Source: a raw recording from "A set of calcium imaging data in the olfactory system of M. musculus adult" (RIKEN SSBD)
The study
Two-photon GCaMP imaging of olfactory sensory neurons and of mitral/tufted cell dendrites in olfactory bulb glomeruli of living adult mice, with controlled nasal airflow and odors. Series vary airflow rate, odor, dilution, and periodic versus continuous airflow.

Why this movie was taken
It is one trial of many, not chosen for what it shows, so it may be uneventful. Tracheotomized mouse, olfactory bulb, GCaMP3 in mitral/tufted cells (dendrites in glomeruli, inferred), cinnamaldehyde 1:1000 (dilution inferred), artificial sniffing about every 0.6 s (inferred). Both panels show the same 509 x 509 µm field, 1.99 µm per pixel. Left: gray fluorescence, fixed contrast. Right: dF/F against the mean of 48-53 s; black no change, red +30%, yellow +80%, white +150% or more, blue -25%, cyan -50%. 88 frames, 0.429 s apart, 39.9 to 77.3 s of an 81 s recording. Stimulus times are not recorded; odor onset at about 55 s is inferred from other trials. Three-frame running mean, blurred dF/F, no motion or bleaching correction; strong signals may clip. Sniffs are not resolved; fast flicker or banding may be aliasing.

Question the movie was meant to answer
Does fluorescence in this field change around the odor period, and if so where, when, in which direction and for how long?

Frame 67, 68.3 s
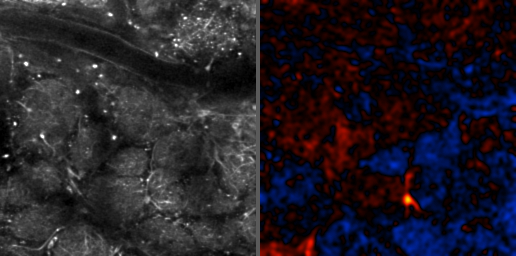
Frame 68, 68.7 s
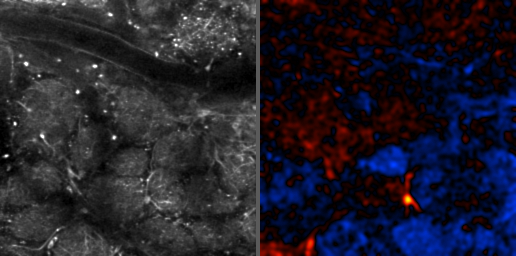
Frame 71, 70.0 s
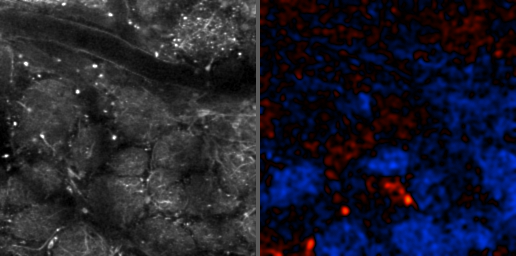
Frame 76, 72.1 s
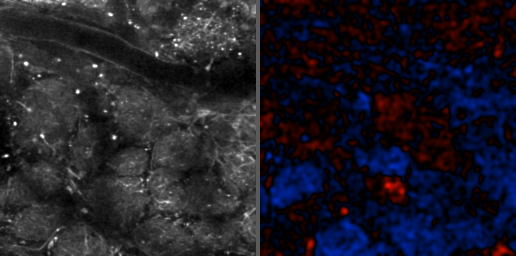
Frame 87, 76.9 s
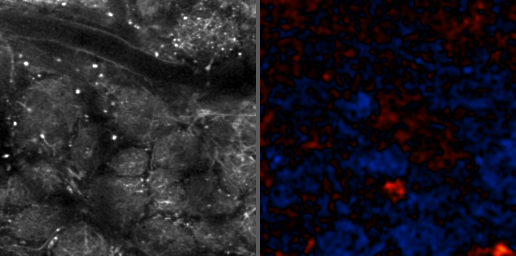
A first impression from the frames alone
Post-odor undershoot is long and does not scale with excitation. The oval unit reaches about 16% below reference at 68.7 s and is still about 9% low at the end. The larger unit below it, excited to a comparable level early on, stays near reference, while a weakly driven lower-left unit dips about 12%. The dipping units mostly had a sniff rhythm before odor and the spared ones hardly did. Undershoot may therefore reveal loss of each glomerulus's airflow-driven drive, as from adapted receptor neurons, rather than after-hyperpolarization scaled to activity. The sharp oval/larger-unit border argues against bleaching and focus.

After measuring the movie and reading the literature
Sniff-driven glomeruli go quiet after an odor
In one mouse trial, 9 of 10 odor-excited regions that had pulsed with the artificial sniffs dimmed below normal when the odor ended, against 1 of 5 excited regions with little pulsing, but why they dimmed was not tested.

The tests that would settle the cause are missing: no airflow-off baseline, no receptor-neuron imaging of this field and no second trial. What follows is a pattern in one movie.

When cinnamaldehyde ends at about 67 s, several glomeruli fall below their pre-odor brightness within about a second and mostly stay there to the end. The oval unit drops about 23% and is still about 14% low at 75-77 s (smaller in the dF/F panel). The larger unit under it had the same peak, 157 against 155%, yet stays near baseline, while two units excited only about 30% dip 14-16%.

The slow scan aliases the 0.6 s sniff to a narrow peak, so each unit's pre-odor rhythm can be measured. Of ten excited units with clear rhythm, nine dip more than 8%; of five with little, one does. Among excited tiles it is 67 of 87 against 4 of 82. Tile undershoot follows sniff amplitude (rho -0.72) more than peak response (-0.53), and each keeps its own contribution (partials -0.65 and -0.47). 'Does not scale with excitation' is therefore too strong: over 18 units the two predict equally, and late in the movie peak predicts better.

Other results also limit the reading. Pre-odor drift, when extrapolated, weakens the tile relation to -0.40 and abolishes the right-edge dip, although adjusting for slope leaves -0.67. Rhythm is smaller afterwards in 61 of 67 dipping tiles but only 6 of 9 dipping units. One unexcited, strongly sniff-locked unit recovers and keeps its rhythm.

The raw-data processing is unlikely to create the pattern. The three-frame mean cuts the rhythm to about 19% and could blur only the first second; fixed contrast alters percentages, but unclipped tiles and the dF/F panel agree. Movement, focus and bleaching do not fit. Absence of motion correction or baseline detrending leaves the drift caveat.

Lost basal, sniff-driven activity is the best reading. Whether it is lost in adapted receptor neurons or by inhibition within excited glomeruli is untested; a unit without basal activity cannot dim either way, and published work notes that detecting suppression depends on baseline activity. The nearest paper opened attributes habituation after prolonged odor to reduced peripheral input (PMC4585128); what is left as new is the dip in resting signal and its tie to sniff rhythm.

The record has no paper text and the probable source, Iwata et al. 2017, was not available. Ten searches found the ingredients but not this relation.

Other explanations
1. Inhibition outlasting the odor within excited glomeruli, limited by basal activity because a silent unit cannot dim (floor effect): about 0.35. It predicts the same counts and reduced rhythm; not separable here.
2. After-hyperpolarization or other recovery scaled to activity: about 0.15. For it: with 18 units peak response correlates as well as sniff amplitude (both -0.57) and better late (-0.53 against -0.37); tile partial -0.47. Against it: the large unit matches the oval's peak and is spared, and weakly driven units dip.
3. Pre-odor downward drift: about 0.1 as main cause. It is real (placebo +0.39) and could account for the right-edge dip, but not the abrupt drop at 68 s or later recovery in the others.
4. Bleaching, focus or movement: under 0.05.
5. Dilution by background fluorescence or black level, shrinking dip and rhythm together: unlikely; matched-peak pair and brightness control argue against it.

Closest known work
NEAREST: PMC4585128 (passages opened): glomerular habituation after 30 s of odor lasts minutes and is attributed to reduced peripheral input. Same: a peripheral origin and glomerular calcium. Differs: it tests later odor responses. Left as new: a dip in resting fluorescence after odor that follows pre-odor sniff rhythm, in one trial.
PMC8059884 (opened): suppression in mitral/tufted cells usually comes with reduced glutamate input, and OSN adaptation is one suggested cause. Differs: the passages read do not relate it to sniff modulation before odor.
PMC6597857 (opened): with artificial inhalation, detecting suppression depends on baseline activity. Same: the floor principle. Differs: suppression linked to inhalation, not a dip after odor.
PMC13116878 (opened): airflow contributes to glomerulus-specific basal activity, and nostril plugging lowers it. Differs: no dip after odor in the passages read.
PMC3027679 (opened): mitral/tufted cells can follow odorless airflow.
PMC3578271 (opened): juxtaglomerular OFF cells, relevant to the late tuft.
PMC3610170 (opened): habituating responses and sniff-based prediction; no such dip in the passages read.
PMC4672005 and PMC7335155 (opened): nothing closer in the passages read.

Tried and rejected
Rejected: bleaching, movement, focus change, repeated frames; clipping and saturation (217 unclipped tiles still give -0.71); the late-lit tuft hiding a dip in the large unit.
Not rejected, and against the reading: drift correction weakens the relation and removes the right-edge dip; rhythm is unchanged in 3 of 9 dipping units; with 18 units sniff amplitude predicts no better than peak response, and worse late; the triangle unit has rhythm and no dip; the cluster beside the mid-upper glomerulus dips 17% with little rhythm. Frequency control: 0.20-0.26 and 0.34 give -0.06 to -0.26, but 0.30 and 0.32 give -0.70 and -0.60, as expected if the short window broadens the peak, so the specificity is coarse. Within the pre-odor period rhythm already fell to 85% in dipping tiles and 77% in the odor-suppressed unit.
A check failed with a syntax error and was rerun as a check.

